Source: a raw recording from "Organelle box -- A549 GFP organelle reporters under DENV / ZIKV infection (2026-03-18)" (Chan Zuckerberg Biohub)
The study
Live A549 human lung adenocarcinoma cells, each well carrying one GFP-tagged organelle marker, are imaged every 6 h with Dengue virus, Zika virus or no virus (two uninfected wells). The collection allows organelles to be compared across these conditions.

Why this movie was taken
It is one of 9 Dengue fields (well C4) with this marker; nobody chose it for what it shows, and it may be uneventful. Left panel: GFP-ATG101, a marker for autophagosome formation sites, as the archive's maximum projection, which may not span the cells' whole depth; gamma 0.7, fixed contrast, brightest parts can saturate. Right panel: label-free phase of the same field, one plane, reconstructed from brightfield. Spinning-disk confocal, 0.353 µm per pixel. Only 4 frames, at 0, 6, 12 and 18 h after the first; filming began a few hours after virus was added, exact delay and dose not given. No channel reports which cells are infected. Cells can move, divide or detach unseen between frames. No correction for bleaching, drift or focus; fields of one well may overlap and are not independent replicates.

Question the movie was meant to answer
In a well given Dengue virus, do the ATG101 signal's distribution and brightness, or the cells' number and shape, change over 18 h, and if so how?

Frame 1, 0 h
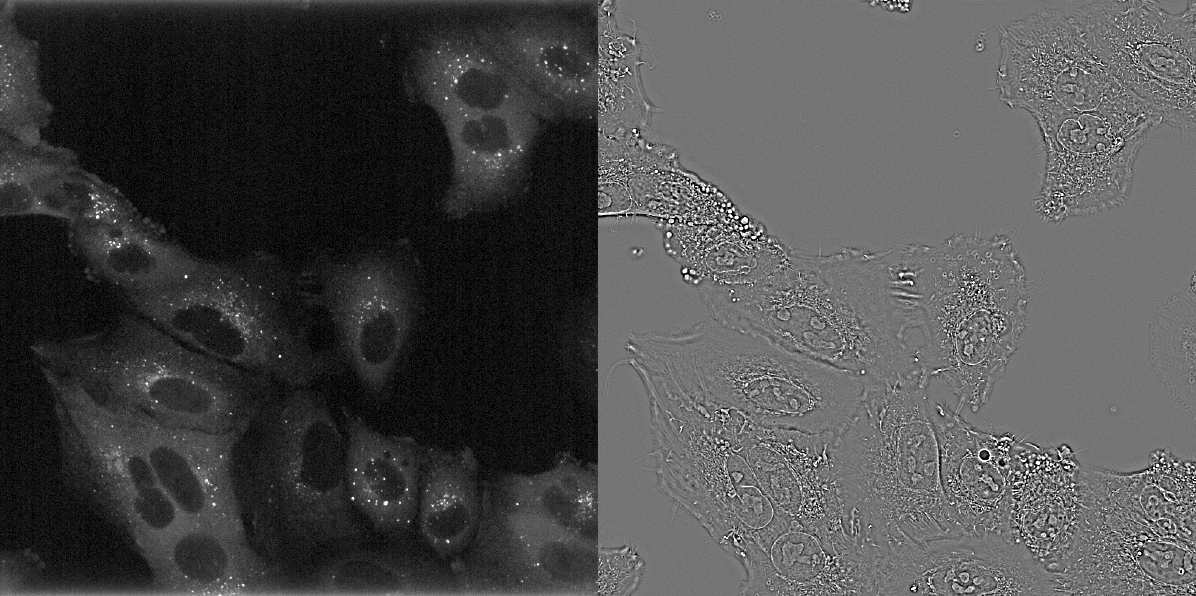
These A549 lung carcinoma cells carry GFP-tagged ATG101, a subunit of the ULK1 complex, which starts autophagy. In other work, ATG101 pairs with ATG13 and, with FIP200 and ULK1, moves from the cytosol to sites usually near the ER, where it helps recruit the lipid kinase and ATG9 vesicles that build a phagophore. Its partner ATG13 leaves after about 3 min, before the autophagosome buds off (PMC7138195), so puncta report initiation, not completed degradation. Dengue virus replicates on remodelled ER and is known to both exploit autophagy (PMC8540618) and disarm it (PMC13392929); the experiment asks whether infection shifts ATG101 between its cytosolic and punctate pools, or alters the cells themselves.

At this point, a few hours after virus was added, most ATG101 is a diffuse cytosolic pool that leaves the nuclei dark. Nearly every cell also holds puncta, densest beside the nucleus, with a few scattered outward; two small cells in the lower island carry coarse ones. These probably reflect basal initiation, though tagged-protein aggregates or autofluorescent lysosomes could contribute. Cells differ in diffuse level and puncta number, which expression differences alone might explain. Most are flat, spread and joined in islands with bare substrate between; several nuclei sit in pairs or groups, suggesting some multinucleate cells. Several cells along free edges, in both the central and lower islands, are granular and blebbed. Uninfected wells also contain blebbing cells, so stress at this stage cannot be assigned to virus.

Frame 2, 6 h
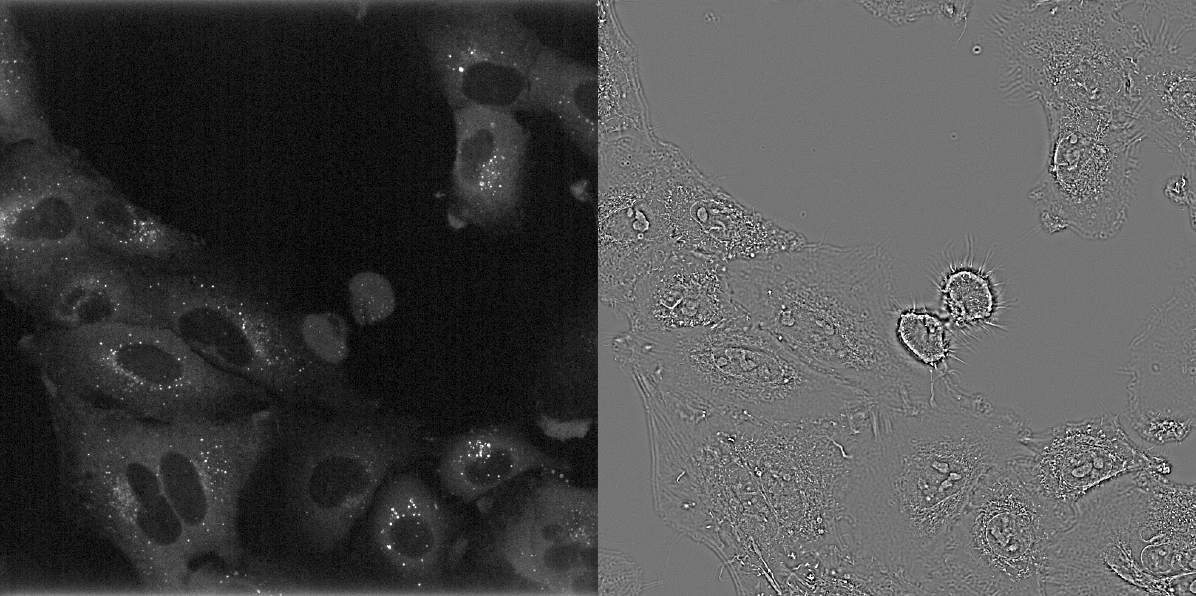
At least some of this population is probably still proliferating. Where a lone flat cell sat at the island's edge, two similar rounded cells now touch, anchored by retraction fibres, most likely daughters just after division. Their smooth outlines argue against apoptotic blebbing, but virus- or stress-induced rounding remains possible because the division itself was not seen. Both hold diffuse ATG101 with only small, faint puncta, about 16 in one and 6 in the other, none as bright as the stronger puncta of flat cells. In other work, CDK1 represses initiation in mitosis and ATG13 puncta return once division ends (PMC7138195); another group also found ULK1 and ATG13 diffuse in mitotic cells but argued that CDK1 promotes autophagy (PMC7282624). Rounding also thickens the cell and can hide puncta.

Flat cells keep their perinuclear puncta. Around one central nucleus these now also line the opposite side, so initiation sites or their carriers were probably redistributed over six hours. Two small cells in the lower island, probably the same as before, still hold coarse puncta, with more bright ones than at 0 h, without a general shift from the cytosolic pool.

Most edge blebs have gone and spread cells occupy those regions, though one cell tip stays granular and beaded, so the earlier stress may have been largely reversible. The paired nuclei in the upper island now appear to belong to separate neighbours, but a large cell in the central island still holds closely paired nuclei in one continuous cytoplasm, so multinucleation remains likely there.

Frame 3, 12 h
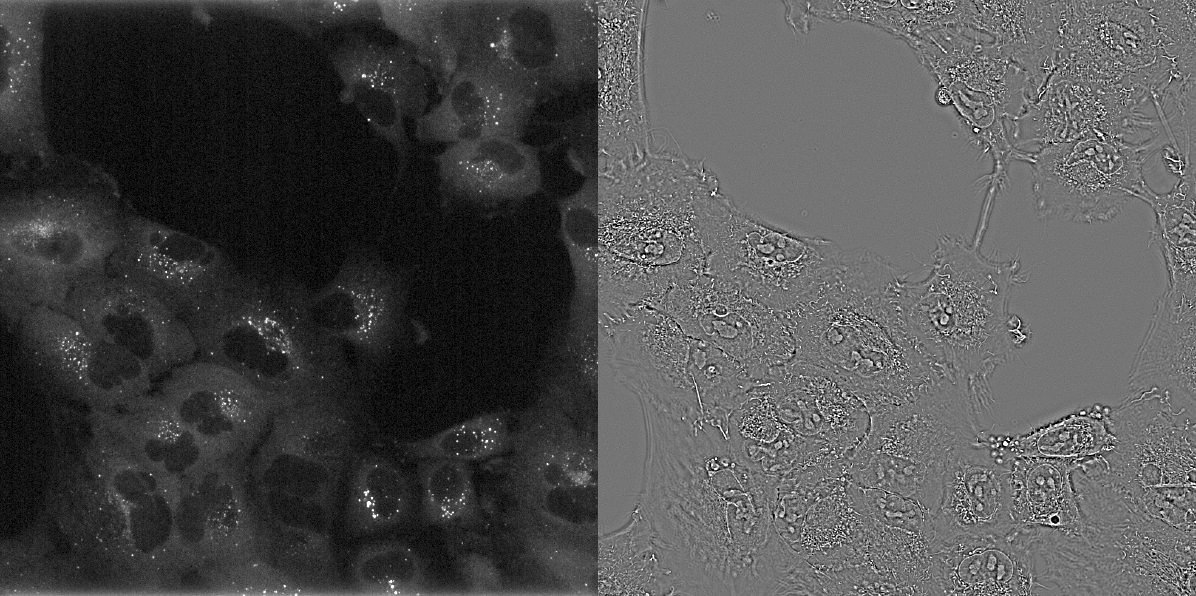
Growth now outweighs loss: more cells fill the gaps, and the central island is packed with smaller neighbours, probably through division plus migration into the field. Where the rounded pair sat, a flat cell with perinuclear puncta is attached to the upper island by a thin tether. This fits post-mitotic respreading better than death, although the second cell cannot be traced.

In the central island, the nucleus ringed by puncta is no longer recognisable. Paired cells there have lobed nuclei, perhaps daughters after imperfect divisions, and several hold ATG101 in compact clusters beside the nucleus. In other cells, microtubule transport gathers autophagic and lysosomal membranes near the centrosome, so this may be repositioning rather than more initiation. Dengue's perinuclear ER remodelling could contribute, but infection is unmarked. The diffuse pool persists, so there is no wholesale recruitment.

One narrow, puncta-rich cell in the lower island has beaded, bleb-like margins, suggesting retraction or local stress; its flat neighbours remain attached, so there is no widespread cytopathic effect.

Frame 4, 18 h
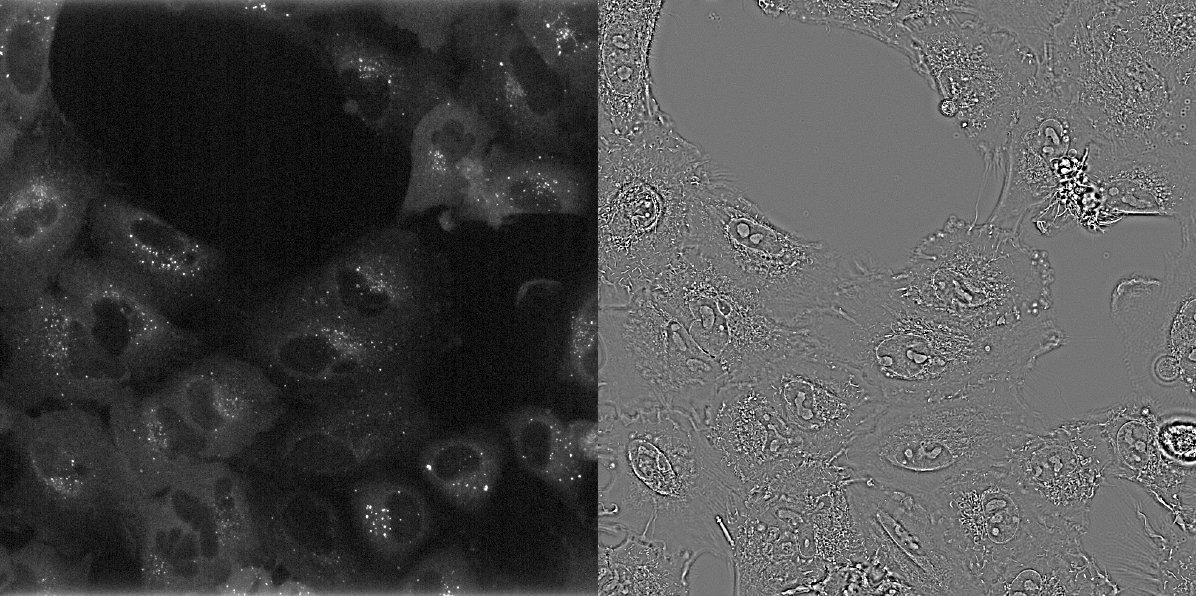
The population keeps remodelling and now contains two or three severely altered cells, but ATG101 shows no shared response. In the upper island, a shrunken, heavily blebbed cell or cluster of fragments lies between two spread cells and probably still holds diffuse ATG101, though it overlaps their signal. It is probably dying; virus, failed division and ordinary culture death all remain possible. A rounded cell at the lower island's edge could be mitotic or dying, and a granular mass is cut by the field edge below the central island.

The earlier tether has given way to close contact between the islands, which fits continued spreading and migration. Across the remaining gap, flat cells have withdrawn and opened new bare substrate, while cells fill more of the space at the central island's outer side, so cell cover and number barely change. The beaded margins in the lower island are gone, but the flat cell that held the tether now carries rows of small blebs along its free edge. Blebbing thus comes and goes from cell to cell, as it also does in uninfected wells.

Central cells keep perinuclear ATG101 in fewer and less tightly clustered puncta, about 27 per 1000 µm² of cell against 34 at 12 h, but the puncta themselves are as bright as before. Some lower-island cells retain coarse ones. The diffuse pool dims modestly, probably through cell thinning or bleaching, since uninfected wells also tend to dim over 18 h. Puncta hold about 7% of the cellular signal in every frame, so initiation sites reposition cell by cell, with neither wholesale recruitment nor loss; attributing any change to Dengue still needs infection labelling.

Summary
ATG101 belongs to the ULK1 complex, which starts autophagy. In other work the complex moves from the cytosol to sites near the ER, helps launch a phagophore, and leaves within minutes. Here A549 cells keep ATG101 mainly as a diffuse cytosolic pool outside the nuclei, with puncta gathered around or beside them, throughout 18 h. At 0 h the cells form flat, separated islands, with several granular, blebbed cells along free edges. By 6 h two rounded, adhering cells, probably fresh daughters, show few and faint puncta, and most of the earlier blebs are gone. By 12 h the central island is more crowded, probably through division and immigration, and many cells cluster their puncta on one side of the nucleus. By 18 h the upper and central islands touch, one cell or cluster of fragments is probably dying, a rounded cell sits at the lower edge, and one central cell has a blebbed margin. Central puncta are fewer per cell area but as bright as before, while some lower-island cells keep coarse ones. Punctum size and position thus vary cell by cell, without wholesale recruitment or loss.

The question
Partly. The movie describes the changes but cannot tie them to Dengue. The overall ATG101 pattern, diffuse with perinuclear puncta, holds in all four frames, and puncta hold about 7% of the cellular signal throughout. Puncta are more compactly clustered in several cells at 12 h. The diffuse pool dims by roughly a fifth to a third over 18 h, but three fields from the two uninfected wells dim by about 10 to 40%, so bleaching, focus or cell thinning is a likelier cause than virus. Visible nuclei rise from about 18 to 24 by hand count, nearly all between 6 and 12 h, and cell cover from 49 to 64%; uninfected fields fill in at least as much. Most cells stay flat and attached; rounding (6 and 18 h), blebbed or beaded margins (somewhere in every frame) and probable death (18 h) are local, and blebbing and rounded or elongated compact cells also occur without virus. There is no widespread cytopathic effect and no ATG101 change clearly absent from uninfected wells, but infection is unmarked, only a few fields were compared, and later effects could be missed.

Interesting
First, the rounded pair at 6 h has few, faint puncta, while a flat cell at that place has bright ones at 12 h. Initiation may be suspended during division and resume afterwards, as reported for ATG13 (PMC7138195), although whether CDK1 represses or promotes mitotic autophagy is disputed (PMC7282624). Confidence is low: identity is uncertain and rounding can hide puncta. Image every few minutes with a chromatin marker and full-depth stacks.

Second, small lower-island cells show coarse puncta in all four frames. The recurrence is clear, although cell identity is not. Since ATG13 stays at a forming site only about 3 min (PMC7138195), these may be repeatedly renewed sites, aggregates or autofluorescent lysosomes. Their presence from the first frame argues against a late viral effect. Test with rapid imaging, FRAP, FIP200 and LAMP1 staining, and untagged cells.

Third, closely paired and lobed nuclei recur throughout (0–18 h), suggesting incomplete cytokinesis or nuclear reassembly errors, or simply young daughters. Confidence that nuclei are lobed is good, and in the cause low. Uninfected fields also contain paired, lobed nuclei, so virus is not needed to produce them. Membrane and lamin markers with lineage tracking would separate the causes, and counts across wells would show whether Dengue changes their frequency.

